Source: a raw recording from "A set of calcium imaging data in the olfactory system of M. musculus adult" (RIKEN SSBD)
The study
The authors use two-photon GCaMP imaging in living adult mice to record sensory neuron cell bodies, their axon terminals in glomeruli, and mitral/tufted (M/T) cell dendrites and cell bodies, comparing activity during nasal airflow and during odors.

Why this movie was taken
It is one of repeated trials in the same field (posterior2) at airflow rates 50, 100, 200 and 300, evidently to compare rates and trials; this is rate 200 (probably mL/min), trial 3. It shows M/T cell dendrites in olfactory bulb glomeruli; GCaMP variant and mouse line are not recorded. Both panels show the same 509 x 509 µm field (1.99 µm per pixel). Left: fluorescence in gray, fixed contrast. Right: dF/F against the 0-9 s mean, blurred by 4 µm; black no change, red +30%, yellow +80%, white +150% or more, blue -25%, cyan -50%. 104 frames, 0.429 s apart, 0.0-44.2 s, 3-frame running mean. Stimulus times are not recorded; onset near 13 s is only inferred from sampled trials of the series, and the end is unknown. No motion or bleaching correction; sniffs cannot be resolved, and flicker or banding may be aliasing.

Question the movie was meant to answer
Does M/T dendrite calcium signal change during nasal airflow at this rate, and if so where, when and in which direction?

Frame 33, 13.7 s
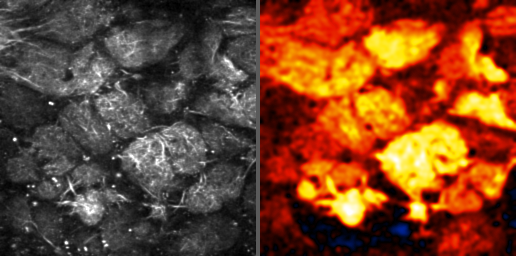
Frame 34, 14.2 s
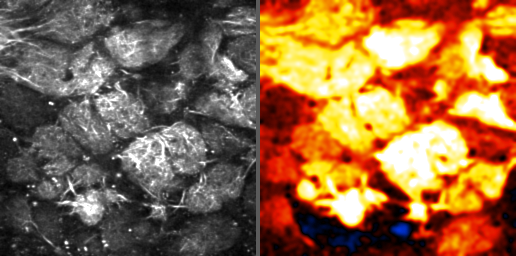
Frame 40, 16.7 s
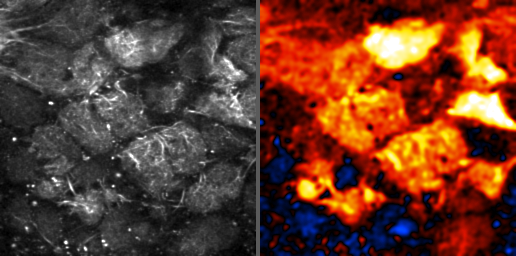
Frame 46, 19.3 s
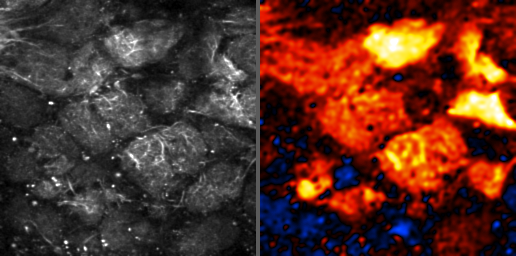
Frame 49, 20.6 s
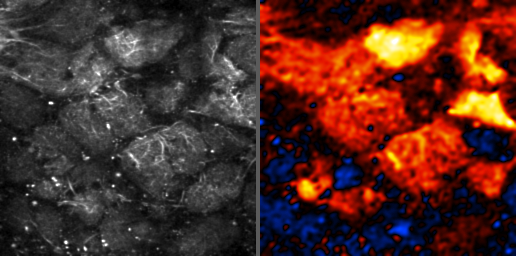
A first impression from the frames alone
One small tuft is suppressed throughout airflow, and its suppression deepens and lifts in step with excitation elsewhere. Seen: it dropped to about -10% at 13.7 s and -20% at 14.2 s, before measurable tissue motion. It stayed 25-30% low, began lifting at about 23.2 s as excitation weakened, and was only about 6% low at 24.9 s. Before flow it swung by about 7-12% over several seconds, so it had resting activity that could be removed. Inference: it may act as a continuous readout of surround inhibition or of lost receptor-neuron input. Its small size is itself odd: it may be a small glomerulus, the edge of one, or the tuft of a few cells.

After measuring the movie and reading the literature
Small dendrite tuft dims whenever air flows
In a mouse's smell centre, one tiny tuft of nerve-cell branches dimmed by roughly a third in all six recordings whenever air flowed through the nose, by about the same amount in gentle and strong flow.

What could not be tested comes first. There is no input imaging, no inhibitor block, no structural stack, no no-flow trial and no brain-state record, so the cause is open and 'M/T tuft' rests on the dataset's label.

Most glomeruli in this field brighten when air flows through the nose. One small feathery patch does the reverse. At rest its signal swings by about 15% either way. Within three frames of flow onset it falls 30%, stays 30-36% down for about ten seconds and lifts as flow ends. This repeats in 6 of 6 movies, at 28-37%, also when the patch is outlined from the other five movies only. In all six the plateau lies below the lowest frame seen before flow.

Could the processing have made it? The 3-frame mean blurs onset by about a frame but cannot make a ten-second drop. I measured the gray panel, so the dF/F colours play no part. Unknown black level changes the percentages, not the sign. The drop precedes tissue motion; half-pixel shifts change the patch by at most about 3.5%. Nearby puncta keep 0.92-1.07 of their contrast during flow, and the surround brightens as the patch dims.

The first reader's second claim, that depth follows excitation elsewhere, fails. Sustained excitation grows from +7% to +117% across rates with no detectable change in depth (permutation p 0.58). At rate 50 the tuft re-deepens to -39% late in flow, when only 5% of the field is above +20%.

Measurements against my reading: the weakest flow gives the smallest mean drop and an uneven plateau, and there the swings grow rather than shrink (5 of 6 show shrinkage). Three rates have one trial each. I also withdraw a tempting result: relative rebound rises with rate, but so does the shortfall in starting baseline, and the absolute level reached is unrelated to rate.

Two mechanisms fit: inhibition already near maximal at the weakest flow, or loss of tonic excitation. Published dual imaging under odour favours reduced glutamate. One neighbour is ruled out as the common inhibitor.

The nearest paper opened reports phasic suppression by clean-air inhalation in tufted and mitral cells; under odour, suppression scales with excitation. What is left as new is a sustained, repeatable suppression of one tuft with no detectable rate dependence. Iwata et al. 2017, the likely source, could not be opened and may already show inhibited glomeruli.

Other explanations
(1) Lateral inhibition graded by summed excitation in the field: disfavoured, about 7%. It would need excitation outside the field to be rate-independent. (2) Saturating inhibition from a few specific glomeruli: open; about 40%. Neighbour B is excited late in flow at 50 but suppressed at 200 until offset, so B alone cannot be the source. (3) Withdrawal of tonic drive from receptor neurons or external tufted cells: about 35%; no input imaging. (4) Focus, motion or absorption as the main cause: about 3%; shift timing, puncta contrast and ring are against it. Axial position is not measured directly. (5) The structure is not an M/T tuft: about 10%; no structural stack. (6) Brain-state change with flow: about 5%; no state record.

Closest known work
Nearest: PMC6597857 (opened): mitral and superficial tufted cells can show phasic suppression linked to inhaling clean air (21 of 231 superficial tufted, 2 of 89 mitral). Same: suppression by air without odour. Differs: single cells and inhalations, not a ten-second flow at several rates. PMC11908152 (opened): awake mouse M/T glomeruli, some purely suppressed; suppression scales with excitation as odour concentration rises. Same: suppressed among excited glomeruli. Differs: odour, and graded. PMC8059884 (opened): suppressive M/T calcium responses nearly always come with lower glutamate, mostly under odour. PMC13116878 (opened): glomerulus-specific basal activity; cites the 2017 paper for airflow activation of 80% of M/T glomeruli. PMC6367436 (opened): strong lateral inhibition from a handful of glomeruli. PMC3027679 (opened): deodorized flow and flow rate change mitral firing in rat. Left as new: sustained suppression of one identifiable tuft, repeated over six trials, with no detectable rate dependence.

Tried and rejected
Depth following excitation, within flow and across rates: rejected. Rebound scaling with rate: appeared in a check, then withdrawn because of baseline differences. Swings collapsing in every movie: 5 of 6 only. Motion and focus: checks. Local absorption: a check. ROI selection bias: leave-one-out ROIs unchanged. Neighbour B as the common inhibitor: rejected. Shared resting rhythm with other suppressed patches: inconsistent in sign. Onset order: not resolvable under the 3-frame mean. A check failed on an import and a check on a print error; both were rerun.

